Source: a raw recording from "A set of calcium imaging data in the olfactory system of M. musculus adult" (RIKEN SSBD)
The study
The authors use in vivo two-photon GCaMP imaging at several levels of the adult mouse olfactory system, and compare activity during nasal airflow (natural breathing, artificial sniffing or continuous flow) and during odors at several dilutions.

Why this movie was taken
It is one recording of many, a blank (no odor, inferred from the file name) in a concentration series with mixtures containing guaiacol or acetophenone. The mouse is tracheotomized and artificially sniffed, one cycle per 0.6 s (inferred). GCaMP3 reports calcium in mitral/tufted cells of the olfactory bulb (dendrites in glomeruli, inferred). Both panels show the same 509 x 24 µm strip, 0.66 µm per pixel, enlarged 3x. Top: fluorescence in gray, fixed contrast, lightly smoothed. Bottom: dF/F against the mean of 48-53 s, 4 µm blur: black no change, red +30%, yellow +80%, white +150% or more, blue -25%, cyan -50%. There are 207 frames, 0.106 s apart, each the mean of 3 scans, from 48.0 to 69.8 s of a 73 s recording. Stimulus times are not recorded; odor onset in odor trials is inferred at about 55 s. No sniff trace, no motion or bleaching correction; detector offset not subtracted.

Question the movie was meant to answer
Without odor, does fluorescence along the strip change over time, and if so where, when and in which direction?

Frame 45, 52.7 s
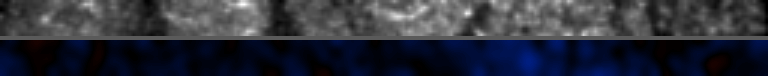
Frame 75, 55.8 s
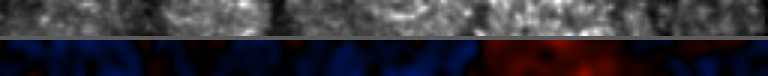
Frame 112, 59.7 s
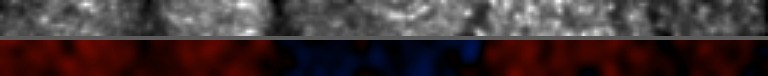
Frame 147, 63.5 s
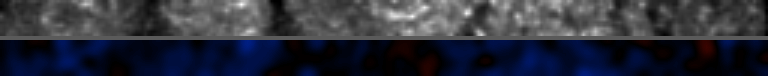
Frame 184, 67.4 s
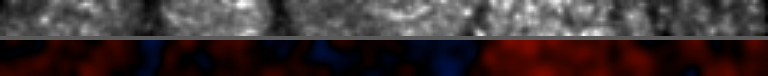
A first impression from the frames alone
The slow calcium rise passes between glomeruli in the order leading, lagging, outer neighbour, unlike the fast sniff order. The leading territory is raised from about 53-54 s, the lagging one jumps at 56.0 s, and the outer neighbour is strong only by 57.9 s. At the end, the leading and lagging territories are near or below average at 61.7 s while the outer neighbour is still raised. In the later recovery the leading territory is positive again at 66.0-66.6 s, while the other two are still below average and recover near 67.4 s. So three slow transitions run in a similar spatial order over seconds. Within a sniff cycle the outer neighbour precedes the lagging territory, so the slow order is not a stretched version of the fast one. The flat central territory lies between them, so a simple spreading wave would have to skip it. A trace stimulus reaching receptor zones at different times, slow neuromodulation, or slow drift in excitability through short-axon cells are possible (inference). The sheet frames fall near one sniff phase, but not exactly.

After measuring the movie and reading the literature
Blank-trial rise fits odor window, not travelling wave
In one trial without odor, five of seven measured stretches of a mouse's smell-processing tissue brightened by about 4-16% around the time odor arrives in other trials, but the supposed slow procession from territory to territory mostly disappears once the breathing rhythm is averaged out.

The test this claim most needs, repetition in other blanks, could not be run, and no valve or flow trace exists. Of the three ordered transitions claimed, none holds fully.

In this single blank, five of seven stretches of mitral/tufted dendrites brighten slowly, by 4-16% in the window taken from odor trials; none of 1000 noise surrogates reached these values. The two central stretches do not rise. They drift down by a few percent and stay down, so this is not a response to the window. Motion and focus are stable.

Onset: the leading territory is first, at 54.1 s by step fit, against 55.6 s for lagging. A common start with realistic noise gives so large a lead in 4.3% of runs, and so early a leading start in 7.5%. A head start is therefore suggested but not established. The outer territory is not last: it climbs as a ramp from about 54.3 s, already positive at about 55 s, before the lagging jump. A noisy step does not mimic this ramp (0 of 150). Being strong only at 57.9 s reflects slow climbing.

Offset: lagging falls first, then outer, then leading, which is not the claimed order. Recovery: lagging does not recover by the cycle mean. The quoted frames sit at different sniff phases, and at one fixed phase lagging and outer were already positive near 66 s. In four odor movies before odor, no order is demonstrated. The fast order is as the reader said: leading, outer, lagging.

The plateau's timing is the useful part. Odor reaches the central stretches at 55.2-55.5 s in four of four odor movies. The pooled blank plateau fits best from 55.3 s, but only three of seven stretches fit within 0.3 s. Against window locking, leading begins too early, F stays raised, and lagging ends below baseline. I infer that the blank delivered its own stimulus, air of changed flow or a solvent or trace odor; the cause is untested. Carryover of the same mixture alone fits poorly, since the central stretches, most responsive to all four mixtures, do not rise. Spontaneous change remains possible.

The nearest paper opened, PMC3027679, already shows that odorless airflow changes bulb output; glomerulus-specific odor-free activity is also known. What remains is different slow time courses in neighbouring territories, in one trial of one mouse. The probable source paper could not be opened. Several blanks with valve and flow traces would decide: a locked plateau should repeat at the same time, a spontaneous one should not.

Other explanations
1. Airflow/pressure change at the blank valve, via mechanosensitive sensory neurons (about 0.3, sub-case). For: airflow effects differ between glomeruli in print. Against: sniff-locked amplitude changes little (outer 11.6 to 15.1, lagging 12.8 to 13.0, leading 11.8 to 15.2%). No flow record: untested.
2. Solvent or trace odor (about 0.3, sub-case). For: outer, leading, E and F are odor-excited. Against the SAME mixture alone: C1 responds most to all 4 mixtures (about +400%) but does not rise in the blank; lagging is suppressed by 3 of 4 mixtures (the strongest, movie 29, raises it later) but raised here. Untested chemically.
3. Spontaneous excitability change or neuromodulation (about 0.3). For: leading starts early, F and lagging do not return to baseline. Against: pooled timing at 55.3 s and amplitude beyond surrogates, but these come from only about 27 s of pre-odor data in the same mouse and may miss rare multi-second events.
4. Ordered slow propagation (about 0.05). For: step-fit onset order. Against: outer starts no later than lagging, offset and recovery orders fail, none before odor.
5. Motion, focus, bleaching (<0.05). Shift SD <=0.1 enlarged pixel. Focus now tested: mean-image correlation between epochs 0.98-0.997 and fine contrast nearly constant (0.236/0.236/0.232 in leading). Against full exclusion: narrow gaps also rise 9-10%, probably spill-over or out-of-focus fluorescence, so a global gain change is excluded mainly by the central stretches not rising.
6. Sniff-phase sampling of stills: reproduces the quoted recovery.

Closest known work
Nearest: PMC3027679 (opened). In rats with artificial nasal airflow, deodorized air alone changes mitral/tufted activity and its respiratory pattern, and a lower flow rate lowers spontaneous rate. Same: odorless airflow drives bulb output, mechanosensation proposed. Differs: single-unit and field recordings; in the passages read, no six-second blank plateau and no comparison of slow time courses between glomeruli. Left as new: only different slow time courses (step, ramp, no rise) in neighbouring territories in one blank.
PMC13116878 (opened): basal activity differs between glomeruli and depends on airflow, cholinergic input and slightly ambient odor; it cites airflow responses in about 50% (sensory axons) and 80% (mitral dendrites) of glomeruli. Differs: awake, maps over minutes, no onset sequence.
PMC7378796 (opened): sniff-locking; same fast rhythm, no slow change in the passages read.
PMC3778317 (not opened, abstract): basal forebrain stimulation alters spontaneous activity for 2-35 s; same timescale, imposed stimulus.
PMC8127944 and PMC4585128 (opened): no odorless-trial result in the passages retrieved.

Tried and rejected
One-cycle means with three bin offsets, step and ramp fits, block bootstrap, pre-odor surrogates, sliding window, fixed-phase sampling, pre-odor cross-correlation, motion, focus, gaps, split halves. Rejected: ordered offset; ordered recovery; outer-last onset; carryover of the same mixture as a complete account; my own earlier reading of the central decrease as window-locked suppression (it continues afterwards). Not usable for order: C1, C2, F and E, whose free step times are poorly constrained. Could processing have made it? Each frame averages 3 scans (0.106 s), far too short to create seconds-long differences. The 48-53 s dF/F baseline sets the zero but not the timing; the display's 4 um blur was avoided by using the gray panel, itself lightly smoothed, with territories tens of um wide. The one-cycle mean blurs onsets by about 0.6 s, so it could not make the 1.5 s leading-lagging difference but does limit the 0.4 s one. The 48-69.8 s excerpt hides slower drift before 48 s. Choosing stills did produce the recovery order.

